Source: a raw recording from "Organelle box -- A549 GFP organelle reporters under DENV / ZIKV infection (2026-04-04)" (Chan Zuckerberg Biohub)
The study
Live A549 human lung adenocarcinoma cells, each well carrying one GFP-tagged organelle marker, were imaged in 3D every 6 h on a spinning-disk confocal, uninfected or infected with Dengue or Zika virus. The collection allows organelles to be compared across these conditions, with one well per condition for this marker.

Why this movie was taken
It is one of nine fields from the Dengue well, D5; uninfected (D4) and Zika (D6) wells were filmed with the same marker and fixed contrast. Nobody chose it for what it shows. Left: GFP-tagged PEX3, a peroxisome marker, as a maximum projection that may not span the whole cell depth (gamma 0.7; brightest parts can saturate). Right: label-free phase of the same field, one plane. Five frames, at 0, 6, 12, 18 and 24 h after the first; filming began a few hours after virus was added, dose not given. 0.352 µm per pixel. No channel reports which cells are infected. Cells can move, divide or detach unseen between frames. Bleaching, drift and focus are uncorrected; fields of one well may overlap and are not independent replicates.

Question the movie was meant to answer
Do the amount, brightness or distribution of the peroxisome signal, or the cells' number and shape, change over 24 h in the Dengue well, and if so, how and when?

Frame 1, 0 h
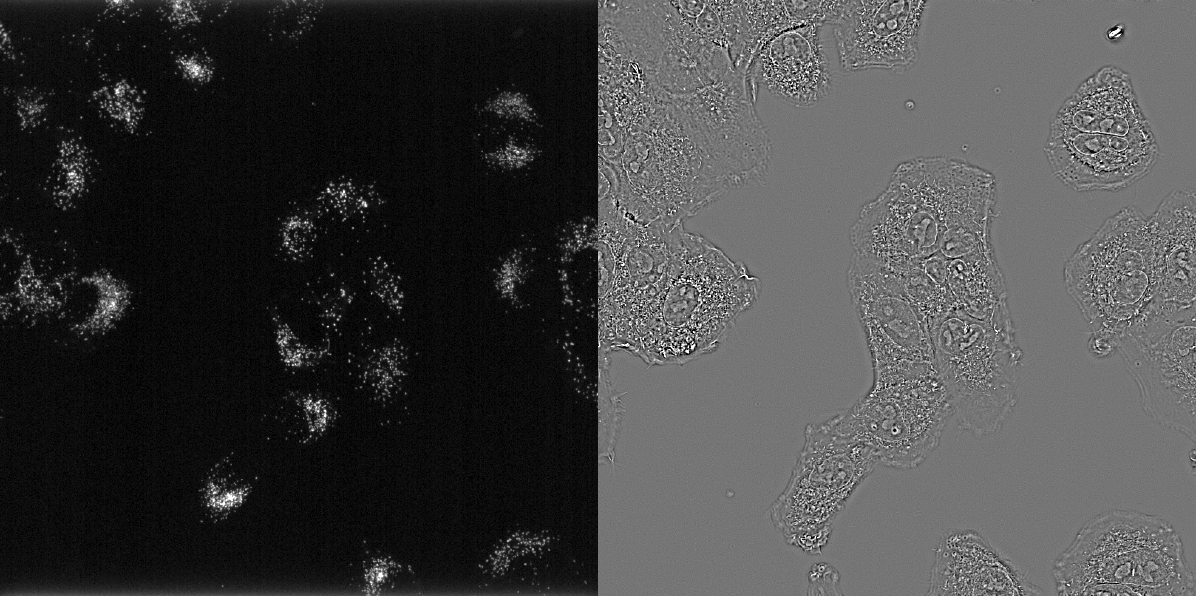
These A549 cells are epithelial tumour cells that grow as flat islands, and each carries many peroxisomes. Peroxisomes break down very-long-chain fatty acids, make ether-lipid precursors and handle hydrogen peroxide. PEX3 sits in their membrane and docks PEX19, the carrier that delivers new membrane proteins, so each GFP-PEX3 dot is probably one peroxisome or a tight cluster. Peroxisomes also host MAVS, which relays viral RNA detection into antiviral signalling. In other work, cells infected with Dengue or Zika lost peroxisomes; capsid binds PEX19, but for Zika capsid the loss did not require that binding [PMC8874546]. The series can test whether any loss emerges here.

At this first time point the peroxisome population looks intact. Nearly every cell holds discrete puncta, gathered in a crescent or ring beside a dark nucleus and thinning toward the spread margins, with little diffuse signal to suggest mislocalised PEX3. Cells differ already: some pack peroxisomes densely on one side of the nucleus, while neighbours in the central island have sparse, scattered ones. One isolated unit holds two nuclei pressed together, with a peroxisome cap on the far side of each. A single lamella surrounds both and no cell border crosses it, so this is probably one binucleate cell, though two tightly joined sisters remain possible. The cells are well spread, with clear nuclei and nucleoli, and almost none are rounded. Virus is already present, so this is an early baseline, and the variation cannot be assigned to infection.

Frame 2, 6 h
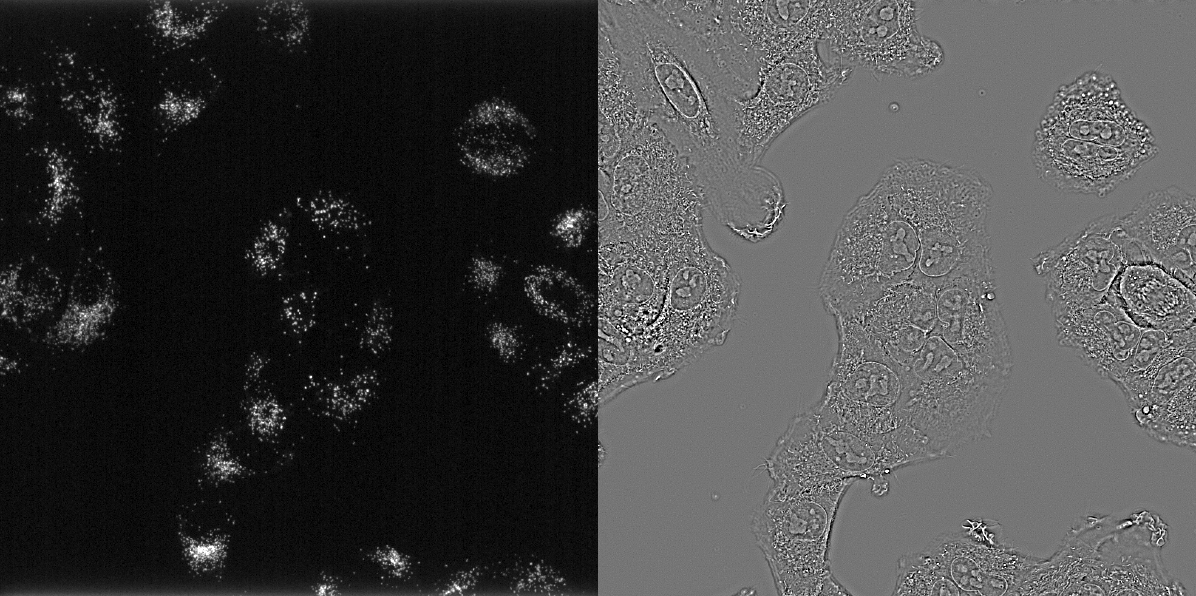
The peroxisome population has been rearranged but not depleted. PEX3 puncta remain discrete and numerous, and cells in the central island still range from dense juxtanuclear clusters to sparse scatter, with no obvious rise in diffuse signal. Peroxisomes travel on microtubules and follow cell polarity, so migration probably explains much of the change. The island's lower end has extended, and its lowest cell still packs peroxisomes on the outer side of its nucleus. In the upper-left group, one cell has stretched out and pushed a ruffled, nearly peroxisome-free lamella into open space.

In the right-hand island, one cell is almost certainly in mitosis. It has become a sharply outlined oval whose nucleus is replaced by a rosette of short rods, probably condensed chromosomes in prometaphase or a metaphase plate seen end-on. Its peroxisomes lie in a ring outside that rosette, kept out of the chromosome and spindle region. The isolated cell's opposing caps now form one near-continuous ring around both nuclei, as expected if they share one cytoplasm. Its smooth lamella has shrunk and bright granules, probably lipid droplets or vesicles, have collected near its margin while its PEX3 signal is kept; this could be early stress. None of this is specific to Dengue.

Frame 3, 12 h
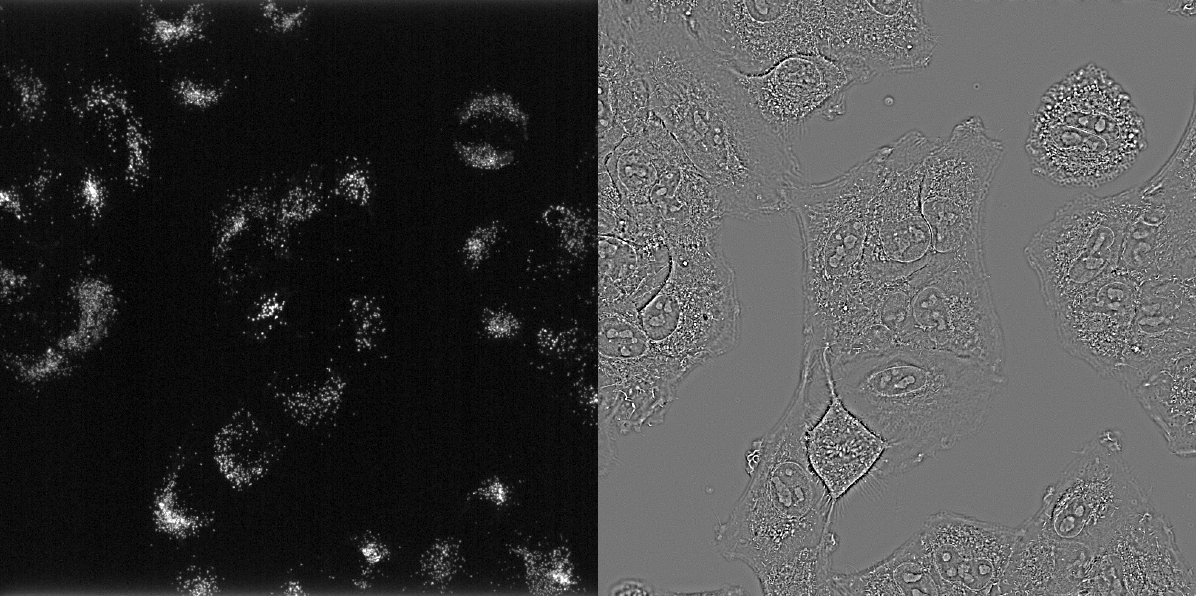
The cells keep migrating and cycling, and their peroxisomes follow, with no general loss of PEX3 signal. The oval cell in the right-hand island is gone and flat interphase cells fill its place, consistent with a completed mitosis, though I cannot identify daughters. In the lower central island another cell is in metaphase: it has pulled in to a compact diamond held by thin tethers, and rod-like chromosomes line up in a plate across its middle. Its peroxisomes avoid the plate and are strongly lopsided, about three quarters of the PEX3 signal lying on one side of it. In HEK293 and HeLa cells peroxisomes gather at both spindle poles in metaphase, which shares them equally [PMC2633614], so this cell may divide them unequally unless they are evened out later. The stretched upper-left cell has spread until its group meets the central island.

Peroxisome populations still differ sharply: one left-group cell carries a crescent of many dim puncta toward its free edge, while a central-island cell has few, brighter ones of about the same apparent width. Differing tag level, or PEX3 per peroxisome, could explain this; size differences below the optical resolution would not show. The isolated binucleate-looking cell again shows opposing caps and has become packed with bright granules out to its edge, so the change begun at 6 h has progressed, yet its PEX3 signal is undiminished. None of these changes identifies a Dengue effect.

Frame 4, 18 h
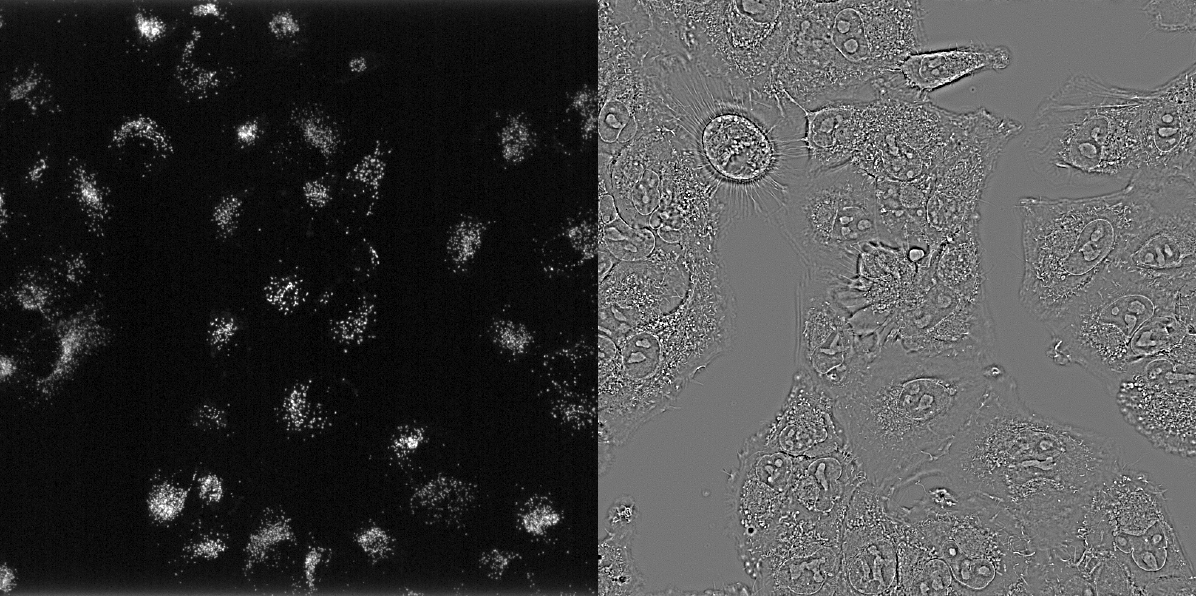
The cells keep dividing and closing the gaps between islands, and PEX3 still marks discrete puncta in most of them, with no general loss. Beside the left group a cell has rounded up on radial retraction fibres, almost certainly in mitosis, with an irregular chromosome mass across its middle. Most of its peroxisomes lie in an arc on one side of that mass, the same lopsided arrangement as in the earlier metaphase cell. The diamond cell is gone. A small cell with a tight peroxisome cluster near its old place may be a daughter; the much brighter cluster beside it is more likely the dense cap of the diamond's former neighbour, because it holds more PEX3 signal than the whole diamond did. The central and lower islands have merged. The granule-filled binucleate-looking cell has disappeared from its place, which flat cells now partly occupy; it detached or moved away unseen.

Within the central island, one patch of membrane has buckled into sharp folds beside a small vesicle, suggesting local contraction or early damage, but nearby peroxisomes remain punctate. The left-group crescent is hazier, possibly because that cell is thicker or out of focus. Many peroxisome populations now sit in compact juxtanuclear clusters, several filling a granular hollow in an indented nucleus. Crowding could produce this. In other work flaviviruses gather ER into perinuclear replication compartments [PMC10754076], but no viral marker shows that here and indented nuclei are common in these cells without virus.

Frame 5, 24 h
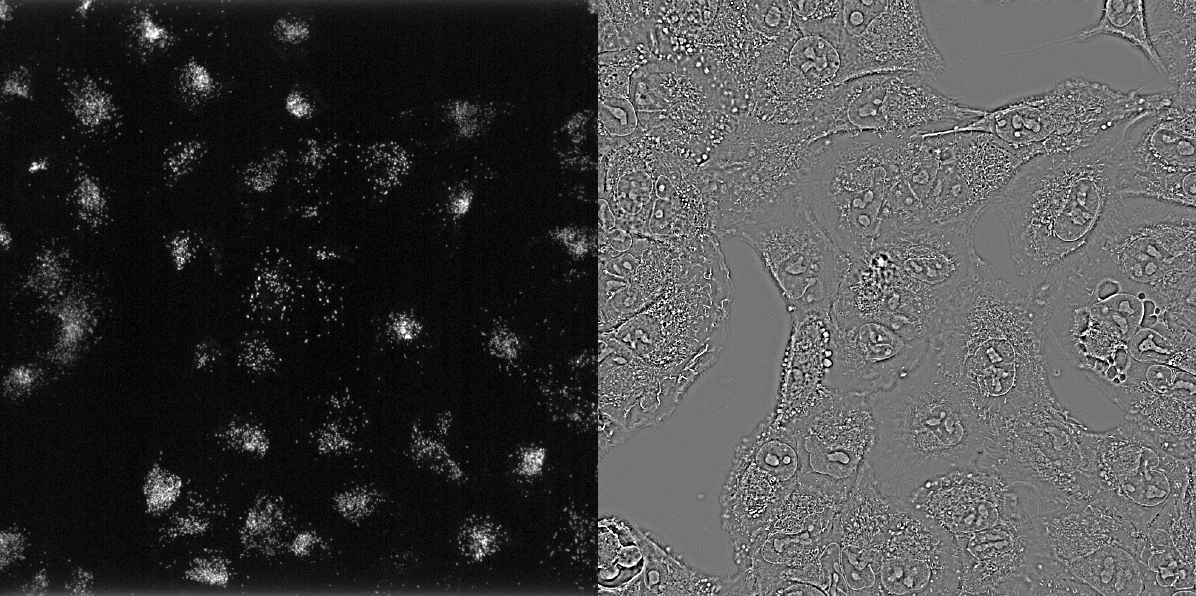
The cells have kept spreading and closing gaps, and peroxisomes remain abundant and punctate in most of them. Stretched cells now bridge the central and right-hand islands, and the rounded cell beside the left group has been replaced by flat cells, consistent with a finished mitosis.

Signs of stress are now more widespread. In the right-hand island, a cell that was intact at 18 h has acquired large clear blebs or vacuoles around its nucleus and lower edge, yet it keeps its nucleus and its cluster of discrete peroxisomes. A cell at the lower-left corner has rounded up with large swollen compartments and is probably dying. Bright granules, probably lipid droplets or vesicles, line the borders of several cells in the upper-left group and stud a narrow cell at the central island's margin, which has only a few dim puncta. In the central island, the buckled membrane has relaxed, leaving a knot of dark granules, possibly ingested debris or autolysosomes. Around it, sparse, bright PEX3 puncta are scattered widely where a compact cluster lay before, probably because a cell has spread or its microtubule organisation has changed.

Over 24 h, therefore, peroxisomes have changed distribution without general loss, and the visible damage is in cell bodies rather than peroxisomes. The altered cells could reflect infection, but without an infection marker they do not show it.

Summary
A549 cells spread, migrate and divide as flat epithelial islands, and their peroxisomes, which handle lipids and peroxide and host antiviral MAVS, follow cell shape and polarity. GFP-PEX3 marks them as discrete puncta, mostly beside the nucleus. At 0 h nearly every cell held such a population, already varying in density. By 6 h cells had migrated and peroxisomes had redistributed, probably along microtubules; one cell, almost certainly mitotic, had peroxisomes around a rosette of chromosomes. At 12 h flat interphase cells occupied its place and a diamond-shaped cell was in metaphase, most of its peroxisomes on one side of the plate. At 18 h a rounded mitotic cell confined most of its peroxisomes to an arc, and membrane in the central island buckled. An isolated, probably binucleate cell filled with bright granules between 0 and 12 h and was gone by 18 h. By 24 h the islands were largely connected, but a few cells looked damaged: one with large blebs or vacuoles, one swollen and probably dying at a corner, and several with bright marginal granules.

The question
Partly. Amount: cells cover about 49, 57, 69, 81 and 88% of the field at the five times, a steady rise, while PEX3 clusters go from about 20 to 35-40, mostly after 12 h, through probable divisions, spreading and perhaps immigration. Total PEX3 signal rises about 1.7-fold, as the occupied area does. Brightness: signal per occupied area stays within about 10%, and signal per cluster and punctum brightness are nearly constant, so there is no general loss or brightening, and saturation is negligible. Resolved puncta per occupied area fall about 14%, whereas three uninfected fields stayed level or rose; two other Dengue fields showed no clear fall, so this is not a consistent Dengue effect. Distribution: it changes from 6 h, with somewhat tighter clusters at 18 h; similar clusters occur in uninfected cells. Shape: most cells stay flat. Bright granules in phase rise about sixfold by a crude count that includes some nucleoli and edges, or more than threefold per occupied area; the two other Dengue fields rose about 2 to 2.5-fold per area, while three uninfected fields stayed level or fell. Large clear vacuoles were also seen in another Dengue field, not in the uninfected fields at 24 h. This hints at stress in the Dengue well, but with one well per condition and no infection marker it cannot be attributed to the virus.

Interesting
1. Mitotic cells place peroxisomes differently: around the chromosome rosette at 6 h, but about three quarters on one side of the plate at 12 h and mostly in one arc at 18 h. In HEK293 and HeLa cells they gather at both spindle poles [PMC2633614]. Viewing angle or division stage could contribute; unequal inheritance is a guess. Image DNA, tubulin and PEX3 every few minutes in 3D and count puncta in daughters.

2. The isolated, probably binucleate cell loses its smooth lamella and gains bright granules over 12 h, then vanishes, while its PEX3 signal is kept. Its peroxisome caps nearly join at 6 h and separate again. Stress from infection, lipid storage or failed division are all possible. Label lipid droplets, a death marker and viral envelope in live cells, filming often enough to see whether such cells detach.

3. Some central-island cells carry few, bright puncta (12 and 24 h), while a left-group cell carries many dim ones of about the same apparent width. Tag level, PEX3 per peroxisome, clustering or unresolved size differences could explain it; the cause is unknown. Stain PMP70, catalase and DRP1 together with viral envelope or NS3, and compare infected cells with neighbours and controls.

